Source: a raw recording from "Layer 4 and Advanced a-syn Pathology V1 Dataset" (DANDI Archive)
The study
Alpha-synuclein preformed fibrils, which seed Lewy-like aggregates, were injected into mouse primary visual cortex (V1), and neuronal calcium was imaged there in vivo: layer 4 at 3-6 months, and another mouse line at about 11-13 months.

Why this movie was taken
It is one of many runs, visual or spontaneous, collected to follow V1 activity after injection; it was not picked for what it shows and may be uneventful. Live Scnn1a-Cre:GCaMP8s mouse 1159, 6 months after injection; the file does not say whether it got fibrils or was a control. The run is labelled DG, read as drifting gratings; stimulus times are not stored. Two-photon GCaMP8s, mainly in layer 4 excitatory neurons, brightens when they fire and does not label aggregates. Left: fluorescence, fixed contrast. Right: same field, dF/F above each pixel's 30th percentile in this clip, 0% (black) to +74% (white); fine speckle is noise, embossed edges are tissue motion. Clip 0-59.6 s, 150 frames, 0.4 s apart, each averaging 4 raw frames (10 Hz); it is an excerpt (raw frames 33-632 of 1500). Frames were rigidly aligned (up to 4 px) and smoothed; bleaching was not corrected. Scale not recorded; the view may be rotated or mirrored.

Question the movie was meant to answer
Which cells in this field change in calcium signal during a visual stimulation run, when, and are any changes shared between cells?

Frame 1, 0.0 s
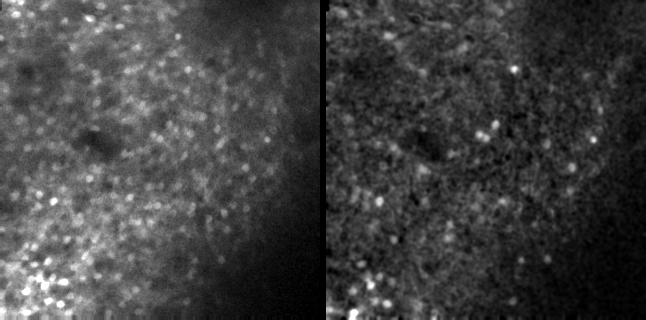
The layer 4 excitatory neurons of V1 fill this field, each GCaMP8s-loaded soma a small bright spot against a haze of labelled dendrites and axons. In mouse V1 these cells receive thalamic input and pass it mainly to layer 2/3. When one spikes, calcium enters through voltage-gated channels, binds the sensor and brightens the soma; the signal then fades over a few hundred milliseconds or more as calcium is cleared. In other mice about 90% of layer 4 neurons respond to some drifting grating, with fairly broad tuning (PMC7092962), so each grating should favour a subset without silencing the rest. The run can show who fires and who fires together, but not where any aggregates lie, nor whether this mouse received fibrils.

At the start, strong activity is sparse. A few somata stand well above the rest: an isolated cell, three close neighbours some way from a dark gap that is probably a blood vessel, and a group in the brightest corner of the field, where expression or focus may also be better. The whole field, even the gap, sits about 12-17% above its clip baseline, so small rises elsewhere need not be firing. The three neighbours may share input, but one frame cannot show whether they rose together, and the clip begins mid-run, so these signals may be decaying from earlier spikes.

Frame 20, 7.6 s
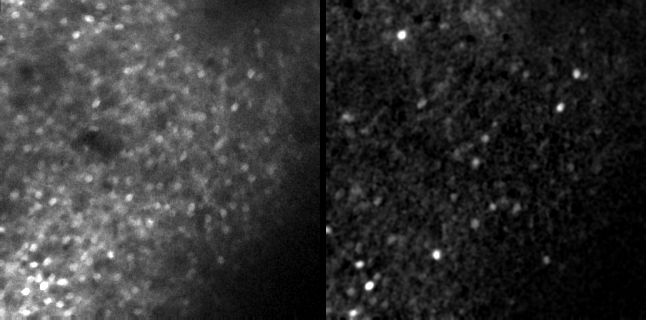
Activity passes from one small set of layer 4 neurons to another. The isolated cell peaks near 1.2 s, then fades over several seconds, longer than one GCaMP8s transient usually lasts, so it probably kept firing at a declining rate. The three neighbours part ways: one of the adjoining pair brightens from 3.6 s and stays strong through 6.4 s while its partner and the third cell fade, which weakens the idea that they share one drive. A cell nearer the bright corner climbs from about 4 s and stays high.

Two neurons near the dim edge of the field are both strongly active by 6.4 s, and another far from them peaks at 7.2-7.6 s. Within the bright corner, some cells dim as others rise. This turnover would fit a new grating direction recruiting differently tuned cells, but spontaneous firing would look similar, and one joint rise does not establish coupling. The diffuse signal drops by about a tenth of baseline in one step at 7.6 s, and the vessel-like gap drops as much, so a slight focus or other optical shift is likelier than neuropil falling quiet on its own.

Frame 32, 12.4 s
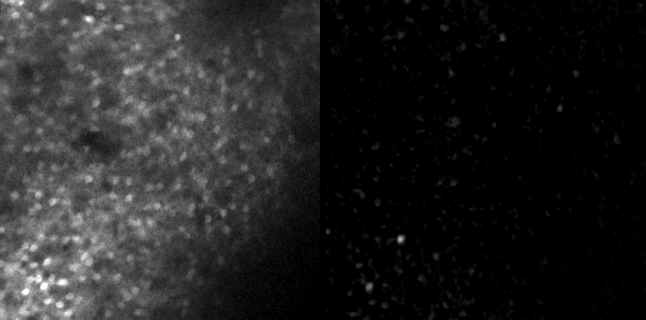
The active layer 4 set winds down, and few new cells replace it. The cell that peaked at 7.6 s holds through 8.4 s, then declines gradually: it is about halved by 9.2 s, still clearly raised at 10.0 s and faint by 12.4 s, so a few further spikes probably slowed its fall. The two neurons near the dim edge decline on a similar course. Two other cells stand out at 8.8-9.6 s and then fade. Near the bright corner, one neuron rises from a faint signal at 11.6 s to become the strongest at 12.4 s.

The neuropil brightens at 8.4-8.8 s, most in one patch, while the vessel-like gap does not follow, which fits shared dendritic and axonal input. The next change differs: by 10.0 s the diffuse signal collapses, partly returns at 11.6 s and falls again, and the gap moves with it each time. The embossed edges at 8.8-10.8 s show tissue movement, so focus shifts probably explain much of this lull, and it need not mark a gap between gratings.

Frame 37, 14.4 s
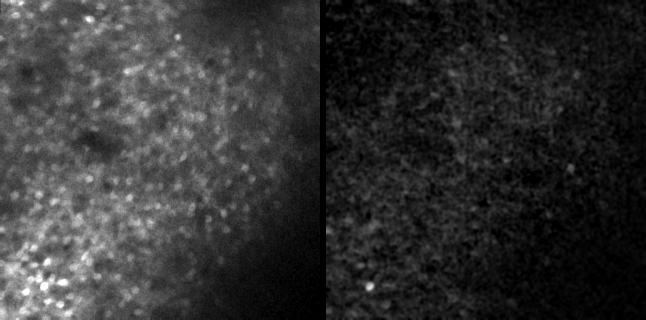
Somatic firing stays sparse while the diffuse signal around it begins to brighten. The neuron that led at 12.4 s decays to near baseline by 13.6 s, a drop over about a second that fits a short burst followed by calcium clearance. Another cell in the bright corner, strongly active early in the clip, does the opposite: it stays at its low through 13.2 s, then climbs to become the strongest in the field at 14.4 s, so it probably began spiking faster again. A neighbour rises beside it at 13.6 s but soon fades, so the two show no lasting shared activity. Toward the dim edge, one of the cells that stood out at 9.2 s is weakly raised again at 14.4 s.

The diffuse signal is almost absent at 13.2 s, returns at 13.6 s, weakens on the dim side at 14.0 s and is widespread at 14.4 s. Many weakly active dendrites and axons could produce this, perhaps as a grating begins, but the vessel-like gap rises and falls almost as much, so small focus shifts probably account for part of it.

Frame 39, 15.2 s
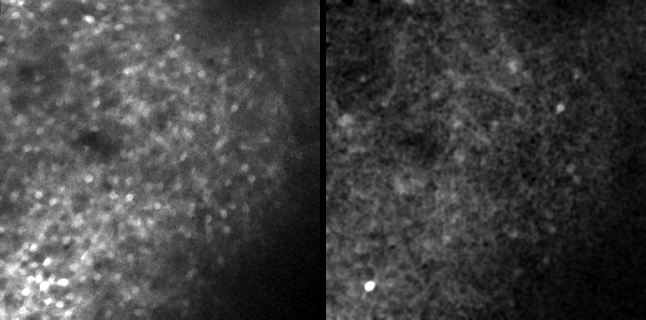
One neuron in the bright corner keeps accelerating, and then the field around it brightens abruptly. That cell, already the strongest at 14.4 s, is at the top of the dF/F scale by 14.8 s and stays there at 15.2 s, so it is probably spiking faster than calcium can be cleared. It rose while the diffuse signal was still weak, so its firing is not simply part of the shared rise.

The diffuse signal does not build steadily from 14.4 s: it dims at 14.8 s, mainly away from the bright corner, then brightens across most of the field within 0.4 s, reaching about 20% above baseline. The vessel-like gap looks dark but rises too, to about 16%, so the rise cannot be read as neuropil firing alone. Shared input to many dendrites and axons, from a grating or a spontaneous change in state, is possible, and several blurred patches may be local neuropil or out-of-focus somata; a focus or other optical shift probably adds much of the field-wide part. Few somata respond clearly: one near the dim edge, among those active at 6.4 s, brightens sharply at 15.2 s, while the weak cell of 14.4 s no longer stands out.

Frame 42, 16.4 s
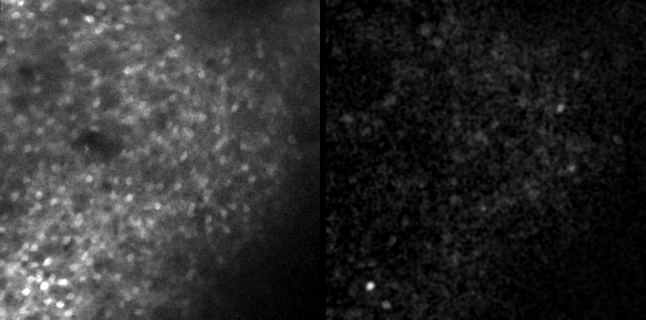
The shared rise subsides over about a second, while the leading neuron in the bright corner outlasts it. The diffuse signal loses about two-fifths of its rise by 15.6 s, changes little at 16.0 s, then falls to a faint remnant by 16.4 s, mostly away from the bright corner. A short volley of input followed by calcium clearance could look like this, but the vessel-like gap falls in step, so returning focus probably explains part of the loss and its length says little about any grating.

The leading neuron stays at the top of the scale through 16.0 s and dims only slightly by 16.4 s, so it probably kept spiking after the shared rise waned. A close neighbour appears at 16.0 s and is already weaker at 16.4 s; two fainter somata farther off also show at 16.0 s, then fade. The cell near the dim edge weakens by 16.0 s but stands out again at 16.4 s, perhaps from new spikes. These staggered responses show little somatic synchrony.

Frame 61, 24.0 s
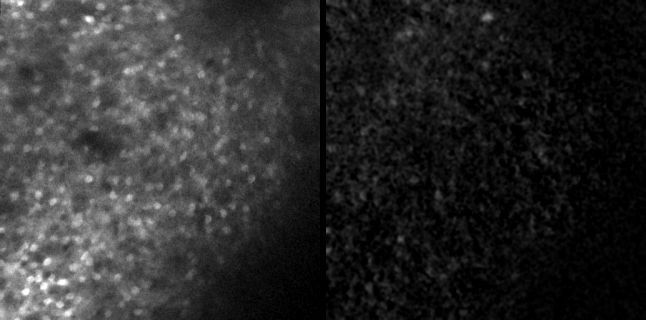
The leading layer 4 neuron in the bright corner finally stops firing, and no lasting group replaces it. It is dimmer by 17.6 s, strong again at 18.8 s, weaker at 20.0 s and near baseline by 21.6 s, which fits renewed spiking followed by calcium clearance rather than one long decay. Close neighbours are faintly raised at 18.8-20.0 s, so they may share some input. Two distant cells also keep a weak signal to 20.0 s, then fade.

Firing then resumes elsewhere: one neuron toward the dim side stands out at 22.4-22.8 s but is quiet by 24.0 s, while another jumps at 23.2 s, peaks by 23.6 s and is still the strongest, though declining, at 24.0 s.

The diffuse signal swings repeatedly. It nearly vanishes outside the bright corner at 17.6 s, returns at 19.2 s, is lost at 20.4 s and peaks at 22.4 s, about 13% above baseline and almost equal everywhere, the vessel-like gap included. So even a change points to focus or another optical shift more than to shared firing. Streaky texture at 22.8 s suggests movement, so a bright spot at the field's edge then may be a cell shifting into view.

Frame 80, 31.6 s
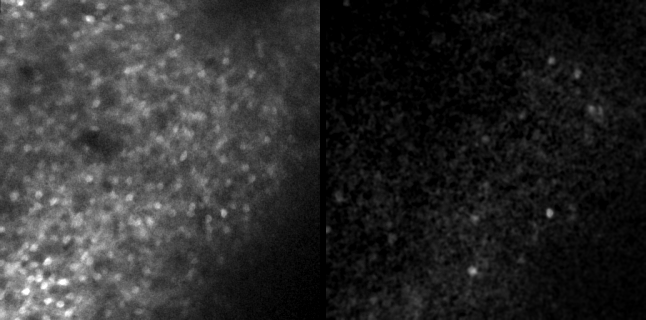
A patch of layer 4 neurons toward the dim edge now fires at nearly the same time, the clearest shared somatic response so far. It follows a lull: the cell leading at 24.0 s has nearly faded by 25.2 s, when almost the whole field is at baseline except one neuron at the field's edge. So broad a drop, gap included, probably includes a focus shift.

One neuron on the dim side leads, the same cell that stood out at 22.8 s; it is active by 29.2 s and strongest at 30.4 s. A few neighbours rise at 29.6-30.0 s and others join by 30.4 s, eight or more in all. They already stand out at 30.0 s, when the diffuse signal dips, so their rise is not just a brighter background. The diffuse signal is high at 29.2-29.6 s and again at 30.4-30.8 s, strongest on the dim side, though the vessel-like gap rises too. By 31.6 s it and most of these cells have faded, but the leader and three cells near the edge stay raised, probably through continued spiking, and a cell nearer the bright corner has appeared.

Such local recruitment fits shared thalamic or recurrent input, perhaps a grating reaching cells with neighbouring receptive fields, but a spontaneous event could look the same.

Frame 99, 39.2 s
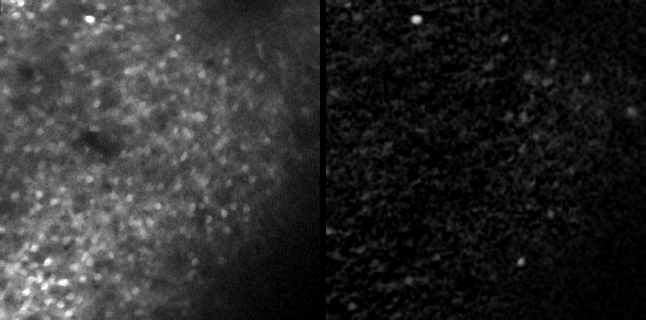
The layer 4 neurons that fired together fall quiet, then a different neuron dominates. By 32.8 s the earlier leader is faint and almost everything else is near baseline, although so broad a drop may again include a focus shift. One mid-field neuron stands out at 33.6-34.0 s, then is gone by 35.2 s, when the earlier leader brightens again; the leader is raised once more at 36.8-38.4 s. Only one cell of its patch clearly returns, at 37.6-38.0 s, so the patch at 30.4 s was probably recruited by passing shared input rather than tightly bound to this cell.

Across the vessel-like gap from the bright corner, a neuron faint at 35.2 s jumps to the top of the scale at 36.4 s. It stays there through 38.4 s and is still strong at 39.2 s, so it probably kept spiking. Neuropil rises around it, then peaks on the dim side at 37.6 s, where it exceeds the rise around the gap, as several scattered somata brighten modestly, then fades. So uneven a rise fits weak shared drive, from a grating or spontaneous activity, but streaky texture indicates that tissue movement contributes. One soma toward the dim side strengthens to 38.8 s as the neuropil falls, so its firing is partly independent.

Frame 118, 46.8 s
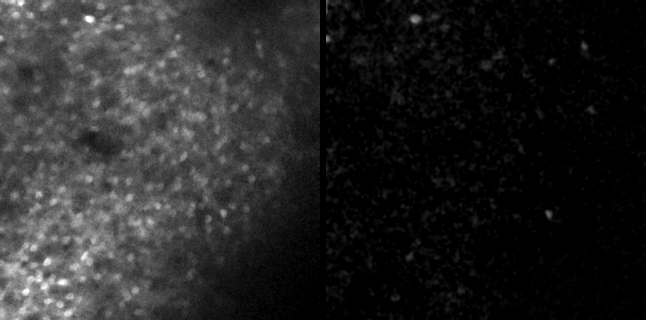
The neuron across the vessel-like gap from the bright corner stays active while the surrounding network falls silent and partly recovers. It has come off its peak by 39.6 s but remains strong, fluctuating, through 41.6 s; it dims by 43.2-44.4 s, recovers somewhat at 45.6 s and is still raised at 46.8 s, about 10 s after its surge. One GCaMP8s transient would not last so long, so it is probably still spiking at a lower and varying rate, though slow calcium clearance in an unhealthy cell is possible. The cell toward the dim side that was bright at 39.2 s is gone by 40.4 s.

Neuropil signal is strongest mid-field at 40.4 s and around the persistent neuron at 41.6 s, then vanishes by 44.4 s. Even the noise disappears then: the whole field, gap included, sits 6-8% below baseline, which points to a focus shift or bleaching more than to reduced input. At 45.6 s the diffuse signal returns broadly, less in the gap, and a cell beside the persistent neuron brightens, perhaps through shared input. Both weaken by 46.8 s, when the leader of the 30.4 s patch, faint at 39.2 s, stands out on the dim side without its former neighbours.

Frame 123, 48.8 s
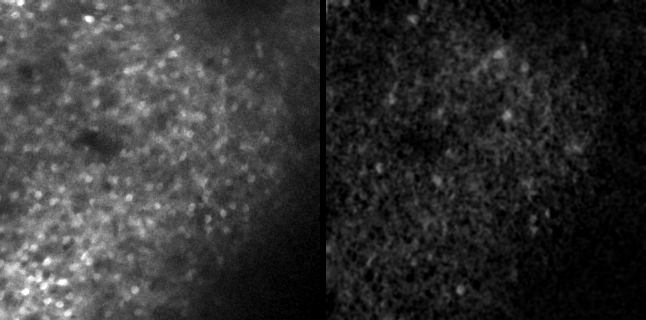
The layer 4 network comes back into activity, mostly as a broad rise in its dendrites and axons. The lull continues at 47.2 s, when a few mid-field and dim-side neurons are faintly raised; one holds through 47.6 s, then fades. Neuropil signal then builds from 48.0 s and is widespread by 48.8 s, about 10% above baseline, with its largest step last, so this onset is more graded than the one at 15.2 s. The vessel-like gap rises only about 3%, unlike at 15.2 s, so this is better evidence for shared thalamic or recurrent input, from a grating or spontaneous, though refocusing after the earlier low could still add to it.

Somata join modestly. One mid-field neuron, already distinct at 48.0 s, strengthens with the neuropil, while several scattered cells stand out only at 48.8 s, so most probably receive the same weak drive. The neuron across the gap from the bright corner keeps a weak signal but does not clearly share in the rise, so its long activity looks largely independent of it. The dim-side cell of 46.8 s had largely faded by 47.6 s.

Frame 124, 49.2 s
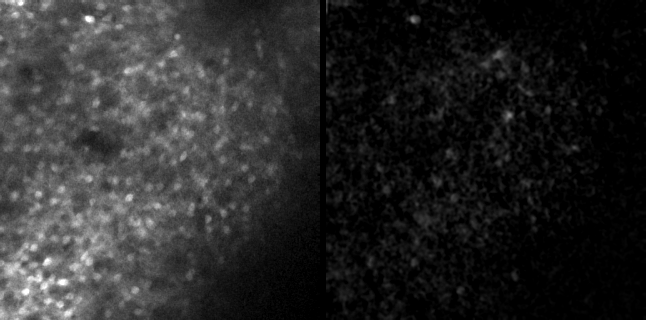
The shared rise in the neuropil ends almost as soon as it peaks, while a few layer 4 neurons keep their signal. Within 0.4 s the dendrites and axons lose about two-thirds of their dF/F across the field, leaving a faint, patchy remnant. The mid-field neuron that led the rise stays nearly as strong, so it probably kept spiking as the common input waned. The persistent neuron across the vessel-like gap also holds, so its activity has not ended, and another cell between them fades only partly. Most of the somata that appeared at 48.8 s are now weak, as expected if they fired only briefly with the shared drive.

So short a peak argues against steady drive from a long grating. GCaMP8s is fast enough for calcium clearance to explain much of the drop. The gap hardly changes as the neuropil falls, and some somata survive, so the loss is probably mostly a real fall in shared activity, although a small focus shift cannot be excluded.

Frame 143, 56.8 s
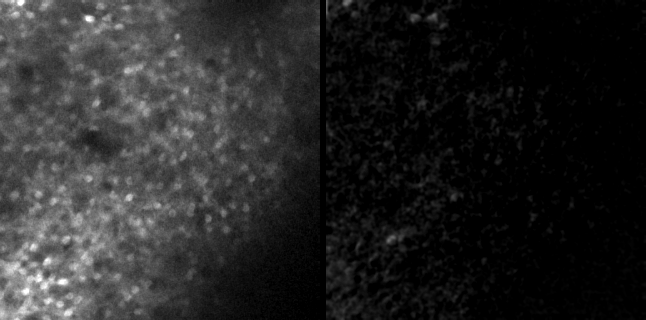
The layer 4 network falls almost silent, then recovers weakly. The mid-field neuron that outlasted the shared rise is gone by 50.4 s, so its extra spiking was brief. A few nearby cells stand out at 49.6-50.8 s, one already faint at 49.2 s, and fade by 51.6 s. This staggered activity within one patch could reflect local shared input, but does not show coupling. The persistent neuron across the vessel-like gap stays raised through 50.8 s, about 14 s after its surge.

At 51.6-52.8 s nearly all neuropil and somatic signal is lost. Fewer spikes probably contribute, but the gap drops as far as the tissue, so a focus shift or bleaching is likely too.

Firing resumes before the diffuse signal does: at 53.2-53.6 s the neighbour of the persistent neuron is the strongest cell in an otherwise nearly dark field, and the persistent neuron is weakly raised beside it; both remain visible at 56.8 s. Scattered somata return at 54.4 s, and one near the gap flares at 54.8 s, then fades within about a second. A cell near the bright corner is raised at 55.6 and 56.8 s. Neuropil signal is broad but streaky at 55.6 s, then retreats from the dim side by 56.8 s; tissue movement or a tilting focal plane explains this at least as well as a new grating response.

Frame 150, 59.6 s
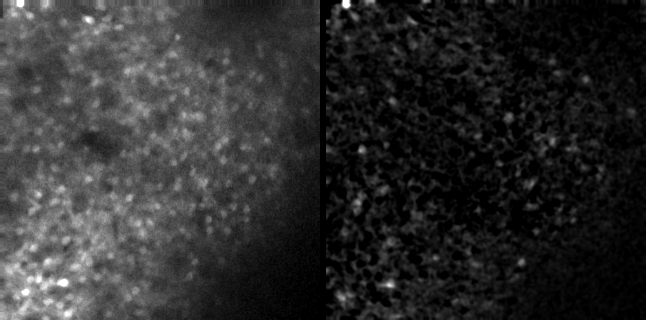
The layer 4 network passes through another lull and then brightens broadly as the tissue moves, so only part of this last rise can be read as firing. At 57.2 s most neuropil and the raised cells at the margin have faded. Two dim-side neurons then stand out at 57.6 s: one is gone by 58.4 s, while the other persists to 59.6 s, probably through repeated spikes, since it was active before the neuropil recovered.

Neuropil signal returns from 58.4 s and peaks at 59.2 s, when a bright-corner neuron becomes strong. Two cells by the vessel-like gap, raised from 58.8 s, part by 59.6 s as one fades. Shared drive or arousal accompanying body movement could contribute. But soma-sized dark holes at 59.2 s, then blurred somata and a shifted field edge at 59.6 s, fit cells leaving focus, so the scattered new spots are uncertain.

Across the clip, activity is mostly sparse and staggered, with brief shared rises that cannot be tied to gratings without stimulus times.

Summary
Layer 4 excitatory neurons of V1 receive thalamic and recurrent input; when they spike, calcium enters and GCaMP8s brightens. Here a few cells fired at a time and the active set kept changing. An isolated cell peaked near 1.2 s, and others took over by 5-8 s. One bright-corner neuron, already strong early in the clip, dipped to 13.2 s, was back at the top of the scale by 14.8 s and faded by 21.6 s. Another, across the vessel-like gap, surged at 36.4 s and stayed raised, unevenly, through 50.8 s; both probably kept spiking. A patch toward the dim edge, a leader and at least eight neighbours, brightened by 30.4 s; most had faded by 31.6 s. The whole field brightened at 15.2 and 48.8 s. The first rise subsided over about 1.2 s and the gap brightened and dimmed with it; the second lost about two-thirds within 0.4 s and largely spared the gap. Near-silent lulls fell between these episodes, but the gap sinks in them too and mean fluorescence falls about 18% from the first seconds to 52-57 s, so focus shifts and bleaching deepen them. The final rise, from 58.4 s, is mixed with tissue movement.

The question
Partly answered. Individual cells and times are clear for strong responders: the bright-corner neuron (14.4-16.4 s), the neuron across the gap (36.4-50.8 s) and the dim-side leader (29.2-31.6 s, and again near 22.8, 35.2, 37.6 and 46.8 s). Shared changes also occur. The dim-side patch at 30.4 s is the best somatic example; at 48.8 s the sharing is mainly in neuropil, with modest somatic participation; at 15.2 s much of it may be optical. Most other somatic responses are staggered, and 0.4 s sampling cannot order spikes within a frame. The 59.2-59.6 s changes are unreliable because cells shift focus. Without stimulus times, no response can be assigned to a grating, and a spontaneous run from the same mouse a month earlier shows broad swings of similar size and speed. Nothing can be attributed to alpha-synuclein.

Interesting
1. Two neurons stayed raised for about 7 and 14 s, far longer than one GCaMP8s transient. This could mean sustained spiking, strong tuning or, less likely, impaired calcium clearance; renewed rises within each episode favour spiking. The persistence is fairly certain, its cause is not. Simultaneous cell-attached recording, and comparing such cells between fibril and control mice, would test this.

2. Two field-wide rises look alike but probably differ. At 15.2 s the vessel-like gap rose about 16% against 20% around it, as expected if focus or illumination changed; at 48.8 s it rose about 3% against 10%, as expected if neuropil fired. Confidence is moderate, since the gap also collects out-of-focus light. Imaging with a calcium-independent red marker, several planes, stimulus times and pupil or running records would separate these causes.

3. Neighbouring dim-side neurons fired together at 30.4 s, but nearly all failed to rejoin when their leader brightened again at 35.2, 37.6 and 46.8 s. This suggests passing shared input rather than a fixed ensemble; confidence is low from one joint event. Repeated gratings, receptive-field mapping and single-cell optogenetic stimulation of the leader would test it.

